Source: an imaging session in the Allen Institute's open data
# The right neuron, half a second too late

One neuron in the motor cortex of a mouse was given control of a water spout. The more it fired, the faster the spout approached. Over 19 minutes this neuron quadrupled its response at the moment of reward, a larger gain than that of any of the 247 cells recorded around it, and the mouse collected water on 86 of 89 completed trials.

Those two facts have little to do with each other. The spout crept forward even when the neuron was quiet, so most rewards needed no burst of firing. The response that grew most came with the lick that released the water, about half a second too late to have helped. Around this cell, the local circuit spent its activity on drinking: one group of neurons fired during licking, a second just afterwards and a third in the pause that followed.

## The circuit and the task

The cells are excitatory neurons 150 µm deep in primary motor cortex, in the upper part of layer 2/3. Neurons of this layer combine sensory and other cortical input, excite one another, and drive the deeper cells that project to the brainstem and spinal cord. Here they carried the calcium indicator jGCaMP8s and were imaged 58 times a second in a head-fixed female mouse aged five and a half months. The record labels this a first session. Activity is given as ΔF/F, the percentage rise in fluorescence above rest. A "burst" means a rise above 50%.

Each trial began with the spout withdrawing and a sound cue. Fluorescence of the chosen cell, the conditioned neuron, then set the rate at which the spout stepped forward. If the spout arrived within ten seconds, which took 13 steps, the next lick released water. After a reward, the neuron had to fall briefly quiet, and the next cue came two seconds later.

A preprint on this task reports that mice typically improve within tens of trials. The conditioned neuron increases its activity more than its neighbours do, and its brief bursts produce most of the spout's travel in the last second before reward (Daie et al., 2026, bioRxiv). The measurements below come from one session in one mouse, which followed that pattern only in part.

## 1. The neuron was mostly quiet when it could earn water

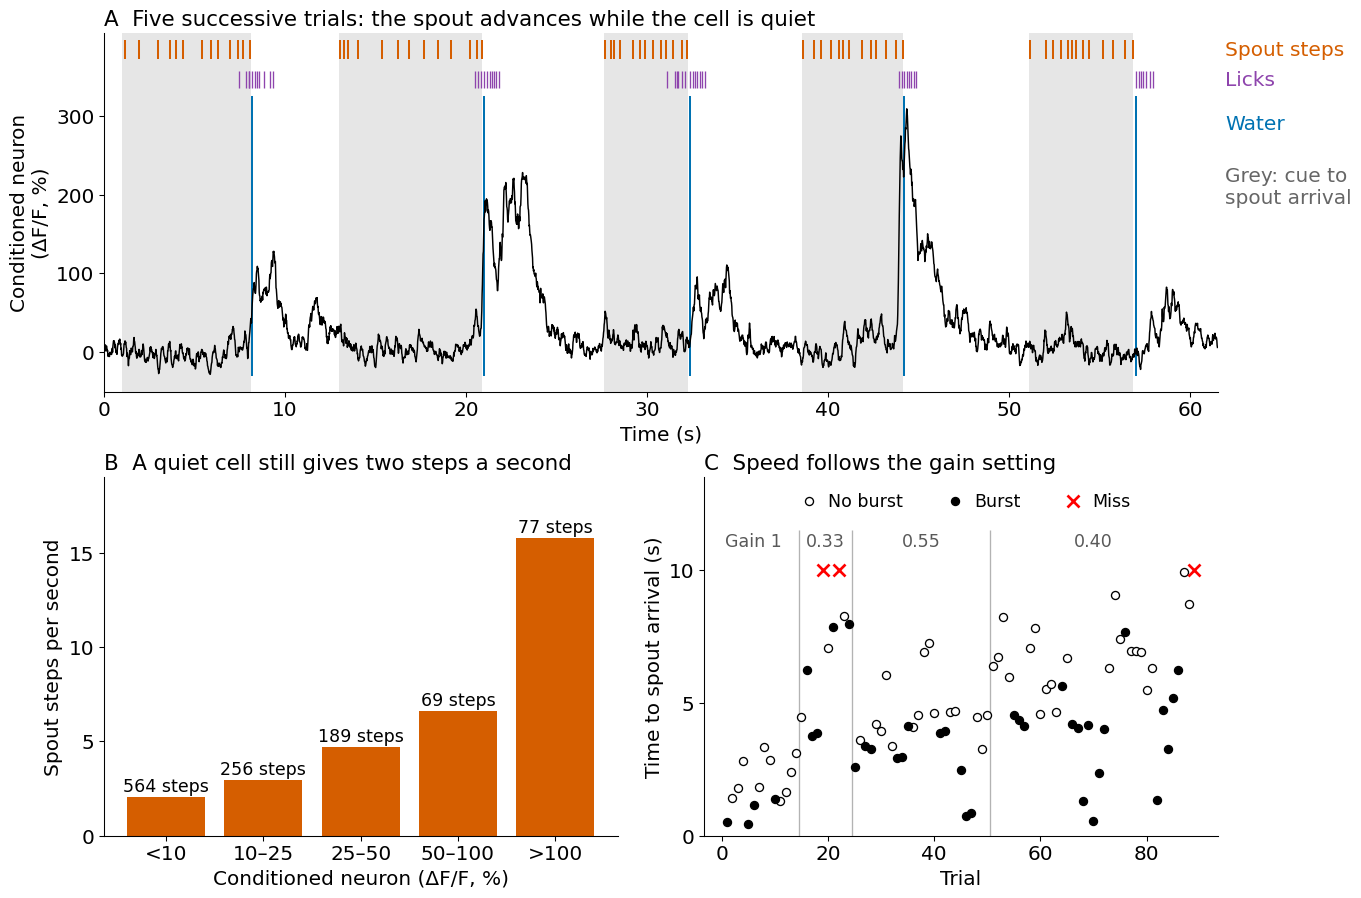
The conditioned neuron did control the spout (panel B). When its activity exceeded 100%, the spout made about 16 steps a second, following the cell with a delay of roughly 0.35 s. But when its activity was below 10%, the spout still averaged two steps a second, enough to arrive in time. On 49 of the 86 rewarded trials the neuron produced no burst early enough to matter. On 19 it never even reached 30%.

The likely cause is that the threshold for movement lay within the fluctuations of the resting signal. With the cell quiet, that signal was above threshold about a third of the time. Upward flickers advanced the spout and downward flickers did not pull it back. Some flickers may have been isolated spikes, and the rest were probably measurement noise and background fluorescence.

The neuron averaged 10% during the wait for the spout and 90% in the three seconds after water. The wait filled 36% of the session but held only 8% of the cell's activity. The rules exaggerate this contrast, since trials follow a quiet spell and firing ends them sooner. They do not explain why the cell burst after 84 of 86 rewards.

Performance mainly followed the gain, the amount of movement per unit of fluorescence, which the experimenter changed three times (panel C). Median arrival times under the four settings were 1.7, 6.6, 3.9 and 5.7 s, always slower when the gain was lower. Bursts did help when they came: under the last setting the spout arrived in 4.2 s with one and 6.7 s without. The mouse did not win back its early speed.

## 2. Its response at reward quadrupled, more than in any other cell

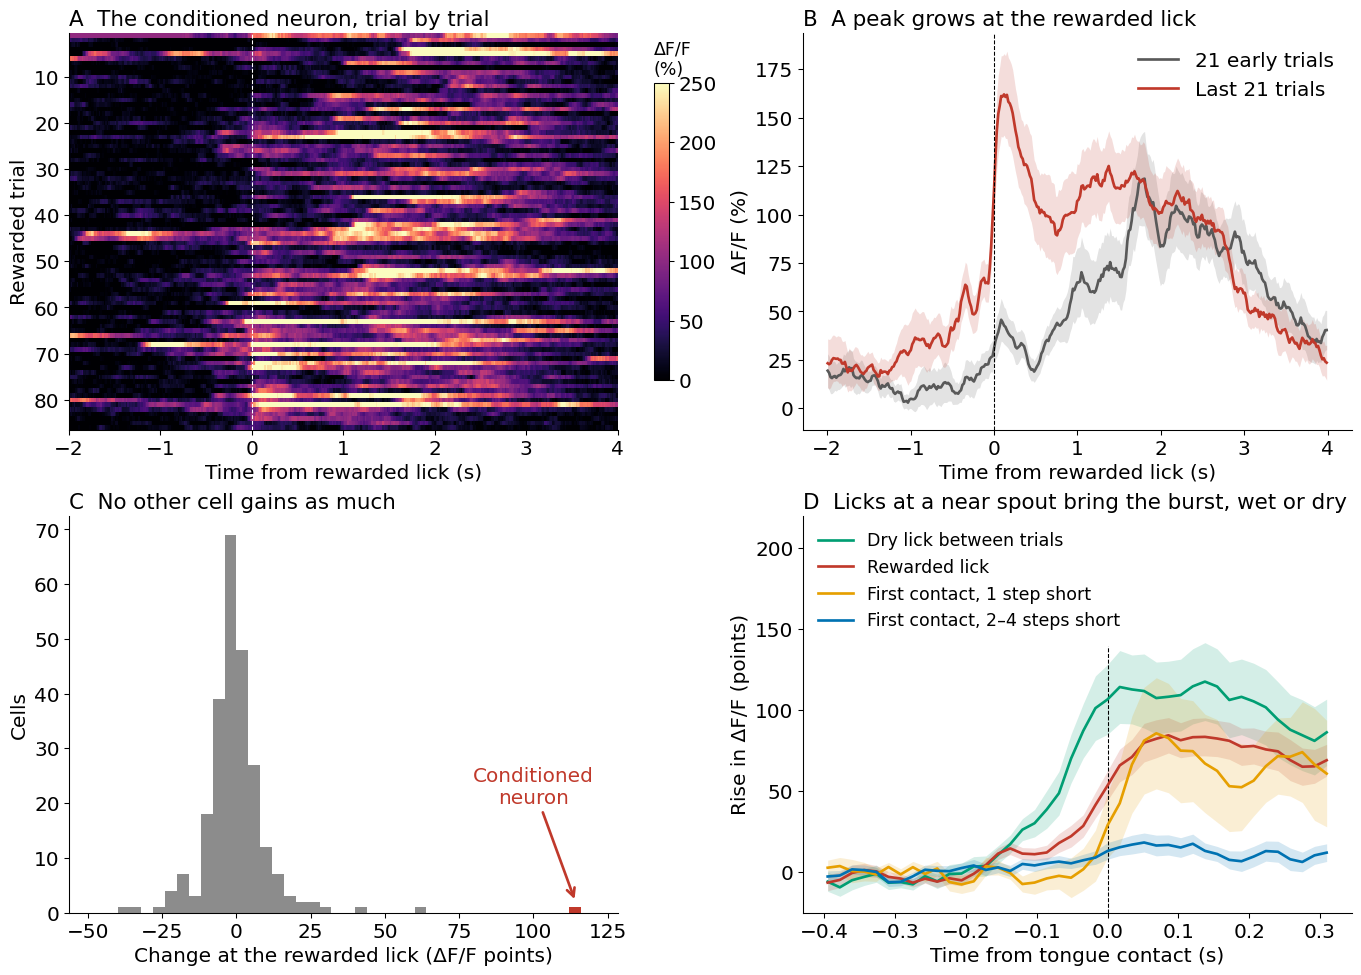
Early in the session the neuron fired mainly one to three seconds after the water. By the end it also had a sharp peak at the rewarded lick itself (panels A and B; shading shows standard errors). Leaving aside the opening trial, activity in the 0.3 s after that lick rose from 38% in the first quarter of rewarded trials to 152% in the last. It exceeded 100% on 2 of the first 21 trials and on 15 of the last 21. Shuffling blocks of trials produced so strong a trend, at any moment around the reward, less than once in a hundred tries.

The change was selective (panel C). The conditioned neuron gained 114 percentage points, the runner-up gained 61, and the median cell lost one. The conditioned neuron still ranked first when each cell was scaled to its own variability and allowed its most favourable moment. No more than ten other cells changed reliably at the rewarded lick. Most weakened, and the two that strengthened most steadily were among the conditioned neuron's most closely correlated partners.

General arousal or drift explains this poorly. The population average at that moment was 21% both early and late, and the surrounding neuropil, the mesh of axons and dendrites, did not change. The growth survived allowing for brain motion and lick counts. Nor had the cell become more active at all times. Its later response after drinking changed little (87% to 111%, not a reliable trend). One rival remains open: near trial 50 the water valve began opening a third longer and the gain was lowered. Growth had begun by then, but most of it came later.

The peak rose most steeply about 0.1 s after the spout had arrived. To cause the final step, it would have had to come about 0.35 s before arrival. Some growth did reach useful times: in the last second that could still move the spout, activity rose from 10% to 28%. That may be the start of real control, although a lower gain would also favour trials that end on a burst. Across the whole wait there was no reliable trend.

One possible mechanism is reinforcement by coincidence. In the nucleus accumbens, reward strengthens the effect of input that was active within about the preceding second (Yamaguchi et al., 2022, Scientific Reports). A similar rule acting on this cell's inputs would not distinguish firing that earned water from firing that merely accompanied it. This is a guess, and it leaves unexplained why the many other cells active at reward did not grow. The conditioned neuron's real effect on the spout may have singled it out.

## 3. The growing burst comes with licks at a nearby spout

The peak looks like a response to water, but the neuron did not need water to produce it (panel D above). Between trials the mouse sometimes licked the dry spout, which was still in its forward position. In the second half of the session the first lick of such a bout raised the cell's activity by about 110 points, compared with about 80 for a rewarded lick. The dry response had grown too, from 55 points in the first half, though the late figure rests on only 16 bouts.

The distance to the spout mattered. On 26 late trials the tongue first touched it when it was still two to four steps short. That contact raised the neuron by only 12 points, against 73 for the rewarded lick on the same trials. On eight trials the first contact came with just one step to go, and the neuron rose by 65 points before any water had been earned.

On dry licks the rise began about 0.1 s before contact, which favours a signal tied to the movement over a response to touch or taste. Neurons in the tongue and jaw region of motor cortex are known to distinguish licks of different direction (Mayrhofer et al., 2019, Neuron). This cell may prefer the tongue or jaw posture used for a nearby spout. If so, it was badly placed for the task, because its preferred action became available only when the task was all but done. The growth could also reflect a gradual change in how the mouse licked, with no change at the cell's own synapses. Licking did change, from about five contacts to six in the second after water. Tongue contacts alone cannot separate the two explanations.

## 4. Three groups of cells take turns around each drink

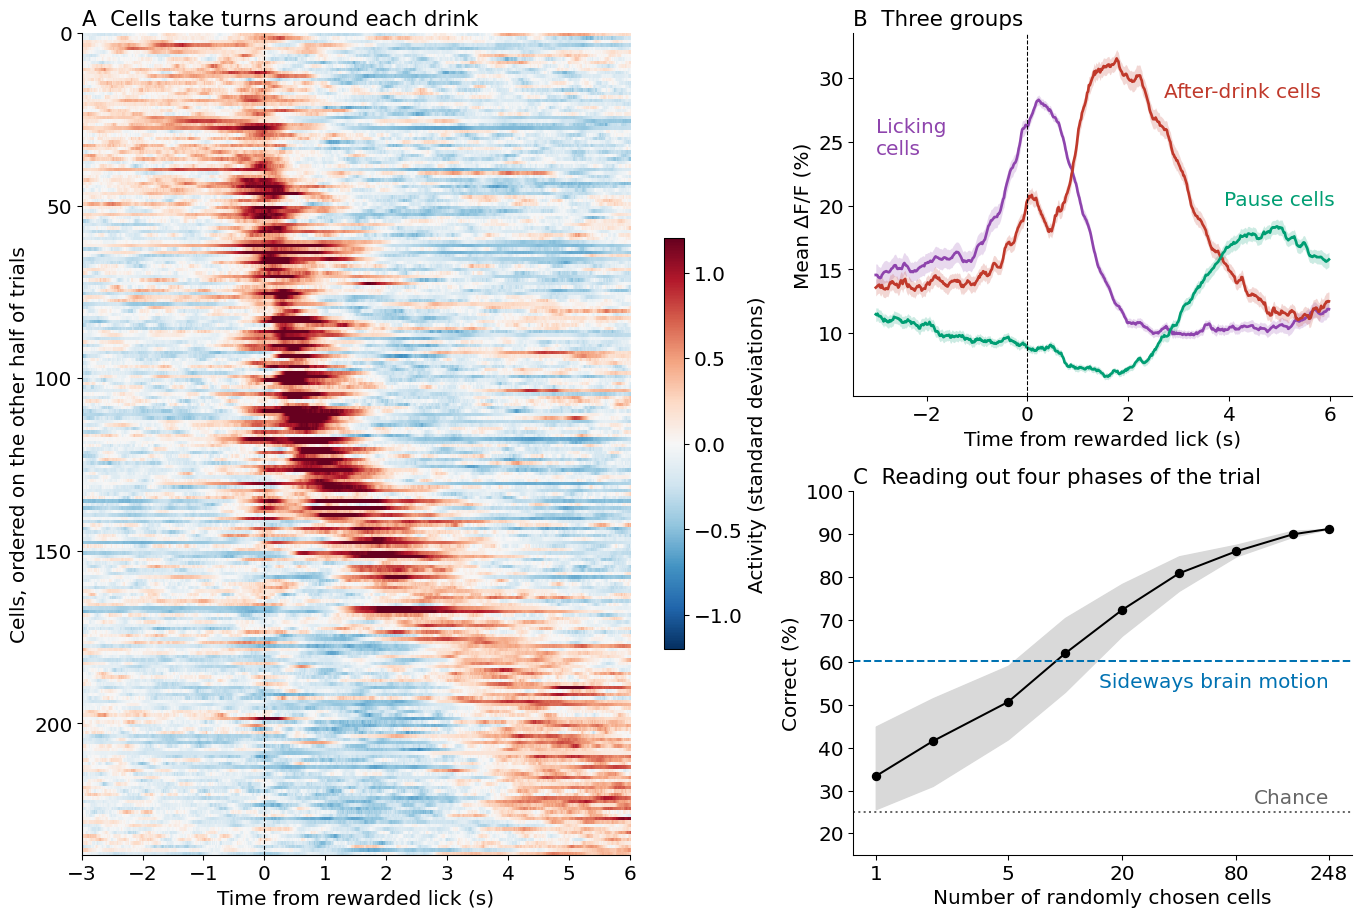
Of the 248 cells, 237 followed the cycle of waiting and drinking more closely than chance allows. Their peaks formed a sequence lasting about six seconds, although contact with the spout usually ended 0.8 s after the water came. The sequence divides conveniently into three groups, and 89% of these cells fell in the same group on odd and even trials.

Licking cells were the largest group, 129 cells or 52% of the total. Most peaked between half a second before the rewarded lick and one second after it.

After-drink cells, 43 cells or 17%, rose as the licking cells fell and peaked one to three seconds after the water. The conditioned neuron was one of them. The group reached 30% after rewarded bouts but only 15% after 24 dry bouts of similar length, although dry bouts also drove the licking cells less. These cells may follow swallowing, mouth movements that never touch the spout, or the reward itself.

Pause cells, 65 cells or 26%, were least active while the after-drink cells peaked. They began rising about three seconds after the water and were most active at four to five seconds.

Licking moves the brain and brightens the neuropil, and both could imitate firing. With those influences removed, 109 licking, 41 after-drink and 63 pause cells kept their identity. The pause group is the most sensitive to background light: only 41 of its cells qualify when none is subtracted. The groups were intermingled, with a slight tendency to cluster. A cell's nearest neighbour shared its group 51% of the time, against 40% by chance.

The code is spread over many cells (panel C). Half a second of activity could identify which of four phases the mouse was in: early waiting, the rewarded lick, two seconds later or four seconds later. On held-out trials, where chance is 25%, one random cell scored 34%, ten cells 63%, forty 82% and all cells 91%. Sideways motion of the brain alone scored 60%, so the phases are partly distinct bodily states. The cells still scored about 90% with motion and neuropil removed. The simplest account is that each group receives input tied to a different stage of ingestion. Nothing here shows that one group triggers the next.

## 5. Lick-like activity during the wait leaves out the conditioned neuron

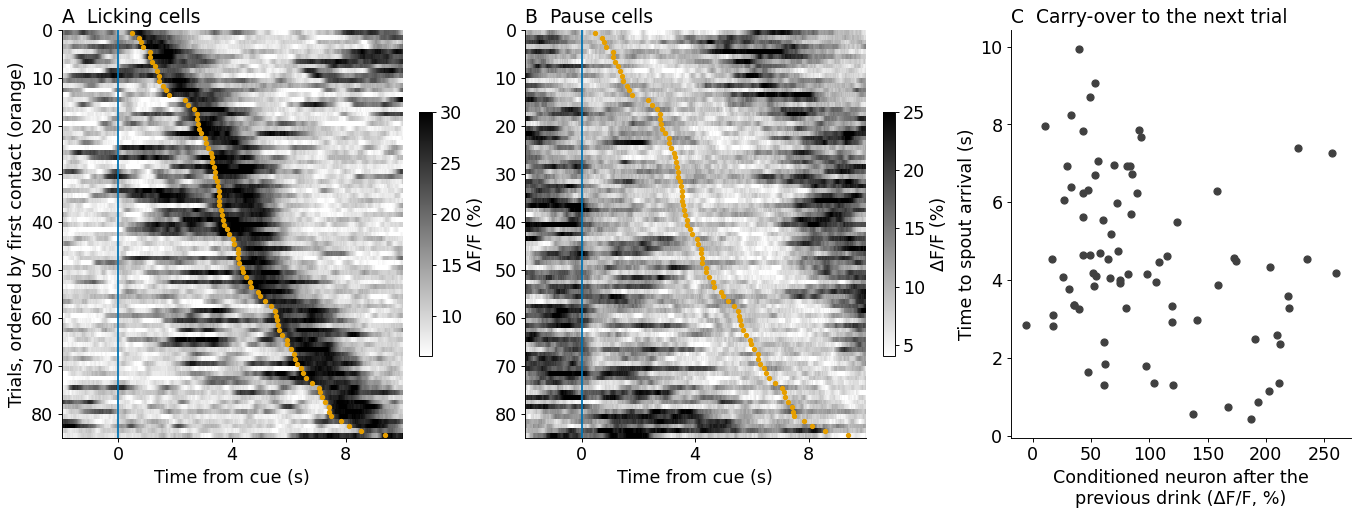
The cue did little to rouse the circuit. Half a second or so after it, 36 cells were reliably less active and 17 more active, and 22 of the suppressed cells were pause cells. As a group, the pause cells fell from 15% to 11%, dropping on four trials in five (panel B). The spout withdrew at nearly the same moment, so either event could be responsible.

The published study found that neurons active before the trial resemble preparatory cells and show the largest changes in connectivity (Daie et al., 2026). The pause cells occupy that time slot, but their activity did not herald a fast trial. It went weakly with a slower one (correlation 0.29), a link that vanished once the conditioned neuron's own activity was allowed for. They may be cells of stillness, though body movement could not be checked. Their rise followed the previous drink, and on the one miss when the mouse never touched the spout, they stayed as active as at their usual peak.

The licking cells showed no long build-up locked to the first contact (panel A). They had completed a fifth of their rise 0.36 s before it and half 0.12 s before it. Brain motion rose just as early, so this lead cannot be counted as planning ahead of movement.

On 31 of 69 trials with a long wait, however, the licking cells also switched on in separate episodes more than a second before any contact. The pattern across cells resembled that of real licking (correlation 0.83), and the brain shifted as it does during licking. The mouse was probably licking at a spout it could not reach. The group's activity during the wait grew with the number of steps the spout had taken, and elapsed time added nothing further, as if the approaching spout drew the behaviour out.

These episodes did almost nothing for the conditioned neuron, which averaged 8% during them and 5% in quiet stretches of the wait. The circuit's dominant pattern of activity left out the one cell that mattered.

## 6. Firing after one drink predicts the next trial

The neuron's firing after a drink predicted how fast the next trial would go (panel C above). After the strongest third of its responses, the next spout arrived in a median of 3.3 s. After the weakest third it took about 5 s. The correlation was −0.28, or −0.44 once the gain setting and time in the session were allowed for.

Slow drift would link neighbouring trials in both directions, but this link ran forwards. The response was unrelated to the speed of the trial just ended (−0.12) or the one before (0.09), and its relation to trials two and three ahead was weaker (−0.14 and −0.24). Apart from the opening trial, only four trials finished in under a second. All four began with the neuron already at 115–187% in the second before the cue, against a usual 18%.

Calcium left over from the drink cannot account for this, because the cell had to fall quiet two seconds before the cue. More probably the cell, or the mouth movement it follows, stayed in an active state for many seconds and flared up again. Strong responses also postponed the next cue, to 8.1 s after water compared with 5.0 s. The longer break may itself matter, since allowing for it weakened the correlation to −0.24. The mouse gained nothing overall: the full interval between rewards lengthened from 11.2 to 12.7 s.

## 7. The groups are barely visible at rest

If the three groups were tightly wired assemblies, their members might also fire together outside the task. They barely did. In two minutes of rest beforehand, which came just after a block of optical stimulation, cells of the same group had average correlations of 0.02 to 0.03, about the same as any two cells. During the task the figure was 0.07 to 0.09.

The overall pattern of which cells fired together at rest matched the task pattern poorly, with a correlation of 0.13. Equally short stretches of the task matched the remainder at 0.59 to 0.81, so two minutes was long enough to reveal strong structure. Rest had little stable structure of its own: its two halves matched at only 0.18. A second rest period after the task matched the task at 0.06, but the cells were then a quarter dimmer and stood out only half as well from their background, so it cannot show whether the task left an imprint.

This favours the idea that shared input during drinking holds the groups together. It does not exclude selective local connections that take effect only when the cells are driven.

## What the session suggests

This patch of layer 2/3 tracked the stages of drinking closely, and its average response at the rewarded lick held steady while one cell's grew fourfold. That cell was the conditioned neuron, in agreement with the sparse changes reported for this task. Its activity in the last second before reward, the published measure of learning, rose from 13% to 46%. Yet the spout arrived without a burst on more than half of rewarded trials, and the largest change came after arrival. A single session cannot show that conditioning caused the change. It does show that a high success rate and a selective increase in the chosen neuron can occur together while the animal has gained little control.

